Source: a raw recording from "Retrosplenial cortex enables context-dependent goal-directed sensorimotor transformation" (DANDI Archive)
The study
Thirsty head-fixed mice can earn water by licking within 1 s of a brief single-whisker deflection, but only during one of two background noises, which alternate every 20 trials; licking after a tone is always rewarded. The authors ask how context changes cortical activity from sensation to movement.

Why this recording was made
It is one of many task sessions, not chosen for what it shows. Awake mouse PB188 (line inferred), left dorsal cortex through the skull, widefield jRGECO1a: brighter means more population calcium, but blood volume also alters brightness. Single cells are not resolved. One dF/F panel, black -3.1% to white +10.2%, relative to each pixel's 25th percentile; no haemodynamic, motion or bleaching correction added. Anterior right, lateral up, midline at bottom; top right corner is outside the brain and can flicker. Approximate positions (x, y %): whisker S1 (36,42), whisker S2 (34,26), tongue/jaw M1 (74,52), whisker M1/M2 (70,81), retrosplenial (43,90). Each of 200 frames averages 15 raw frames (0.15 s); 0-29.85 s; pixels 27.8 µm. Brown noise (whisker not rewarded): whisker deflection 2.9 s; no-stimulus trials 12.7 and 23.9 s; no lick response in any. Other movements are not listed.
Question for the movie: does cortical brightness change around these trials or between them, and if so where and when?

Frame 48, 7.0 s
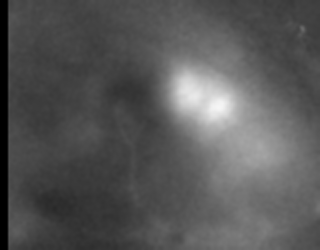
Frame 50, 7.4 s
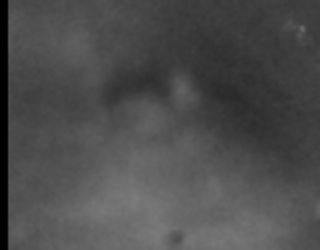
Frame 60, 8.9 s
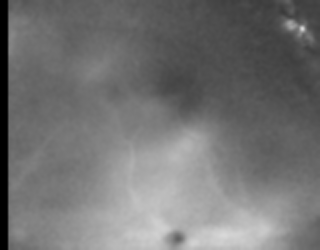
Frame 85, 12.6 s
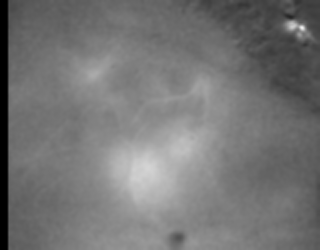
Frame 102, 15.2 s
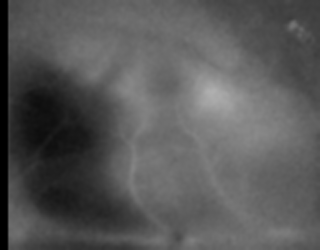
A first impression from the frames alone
A somatosensory patch and a frontal patch activate together and fall silent together. Seen: at 6.8 s the patch anterior to whisker S1 is bright with a separate frontal spot near whisker M1/M2, and dimmer cortex lies between them. At 21.3 s the same arrangement appears as a negative: the S1 patch is below the display limit and a small separate frontal low lies at nearly the same frontal site. At 19.1 s a focus near whisker S1 and S2 again accompanies frontal brightening. At 25.5 s the two lows merge, after a more anterior frontal low had already begun at 24.6 s. An earlier note called the 21.2-21.9 s frontal low tongue/jaw M1, but in the 21.3 s frame it lies nearer whisker M1/M2. Established: mouse whisker S1 and whisker motor cortex are reciprocally connected. Inference: loss of firing may spread through the same long-range loop as activation, so the silences would be network events rather than local shadows. The early frontal drop at 24.6 s leaves open that frontal cortex sometimes leads.

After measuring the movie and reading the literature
A touch patch and its frontal partner covary
In a stretch of a mouse recording without rewarded licking, one patch of touch cortex and a small frontal spot tend to brighten together and, less reliably, dim together, as expected from the known wiring between touch and movement areas.

The first reader proposed that a touch-cortex patch and a frontal patch brighten and fall silent together, with silence spreading through the whisker S1-M1 loop. The tests that this mechanism needs (lead-lag at 100 Hz, haemodynamic correction, face video, frontal silencing) could not be run, so it is untested.

Two of the four named episodes show a separate pair: bright at 6.75 s and dark at 21.3 s. The 19.05 s focus is a different patch, 25.5 s is one merged low, and the 24.6 s frontal drop is about 1.5 mm from the partner site. The site lies between the whisker M1/M2 and anterolateral markers.

Beyond these frames, seeding from the patch after removing drift and the shared signal gives a frontal maximum at the same place (r 0.34, and 0.30 without the named frames). Compared with points equally far from the patch, the site rises in 18 of 21 bright events and dips in 11 of 16 dark events in this movie. Dips recur in three other calcium movies (29 of 37 events in all four), rises in only one of those three.

Several measurements go against strong pairing. Without median removal the dip is significant in two of four calcium movies, not in this one (p 0.07). The site is below the field in only 19 of 32 S1-low frames and clearly above in 6. The S1 low lasts about 1 s while the site recovers. Outside the named episodes this movie's dip is not significant. The tdTomato clip shows no significant dip, but its S1 excursions are so small that it is a weak control, and the shift test is liberal.

Processing matters. Median removal sharpens the local contrast; averaging to 0.15 s hides any lead; display clipping at -3.1% hides the depth of S1 lows; and this clip is 30 s, with the site chosen from it. Changes of 2-3% within 0.15 s are too fast for blood (inference), but slower blood signals are uncorrected.

The best explanation is ordinary topographic coupling, direct or through common input, with some continuous spread. The frontal peak differs between seeds, resembling the published mapping of lateral touch cortex to anterior motor cortex (PMC11469677). The source paper computes spontaneous seed correlations and names whisker M1/M2 as a linking node, without, in the passages read, separating dark events. What is left as new is a modest, unsettled sign that brief local lows also carry the frontal partner, in two mice.

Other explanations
1) Common drive (thalamus, unlisted facial movement, arousal): fits as well as direct transmission; not separable at 0.15 s without video. Included in the 75%.
2) Continuous spread from S1 through orofacial cortex: contributes. Low-minus-mid map: between -0.71 and -0.48, site -0.33, tongue/jaw M1 -0.33; frame 171 is one merged low. It does not predict the separate trough in frame 143. About 20% as main account of the lows.
3) Median removal as cause of the local dip: partly live, since main and other3 lose p 0.05 without it; other2 and other6 keep it.
4) Haemodynamics: unlikely for the fast events. Patch falls 1.39 to -1.92 and recovers -3.1 to -0.93, each in one 0.15 s frame; tdTomato S1-minus-field s.d. 0.11 against 0.65-1.38. Slow blood signals uncorrected, and the relative tdTomato pattern is not smaller.
5) Motion or laser: unlikely. Shifts of about 0.4 px or less in 7 of 10 frames tested, three fits failed; no laser listed in this file.

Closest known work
Nearest, opened at passages: PMC11469677. Axons and optogenetic widefield jRGECO1a mapping in awake mice; the frontal hotspot moves anteriorly as the stimulated S1/S2 site moves laterally. Same: discrete topographic frontal partner, same indicator. Differs: evoked activation. Left as new: only the spontaneous dark events, shown weakly here.
PMC13313688 (opened): spontaneous seed correlations in this dataset, no sign split.
PMC5401891 (opened at passages): its background says silent and active states alternate, can be local, occur in quiet wakefulness, and propagate along major pathways; its own data are global depolarising waves during recovery from anaesthesia.
PMC6829116 (opened at passages): human fMRI coactivation; cites Mohajerani 2013 and Matsui 2016, not read.
PMC10102016 and PMC12632314: abstracts only, motor cortex effects on S1 and induced OFF periods.

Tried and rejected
Ring of neighbours, replaced by equal-distance arcs because the ring includes points nearer the seed. Seed maps split by S1 level do not establish paired lows: low-tercile peak at (202,154), high-tercile at (202,222), neither at the site; uncorrected high-quartile r at the site 0.1-0.2. In the 22 named-episode frames alone the maximum is at (200,130), not the site. After 20.5 s without named frames it is also at (200,130). Onset averages show no frontal lead. Circular-shift p values are liberal: off-site angles reach p 0.005 or less even in tdTomato. Main's site came from its own seed map (circular); other movies used it fixed. Not possible here: 100 Hz lead-lag, haemodynamic correction, face video, frontal silencing. No searches left for a dedicated search on local off states.

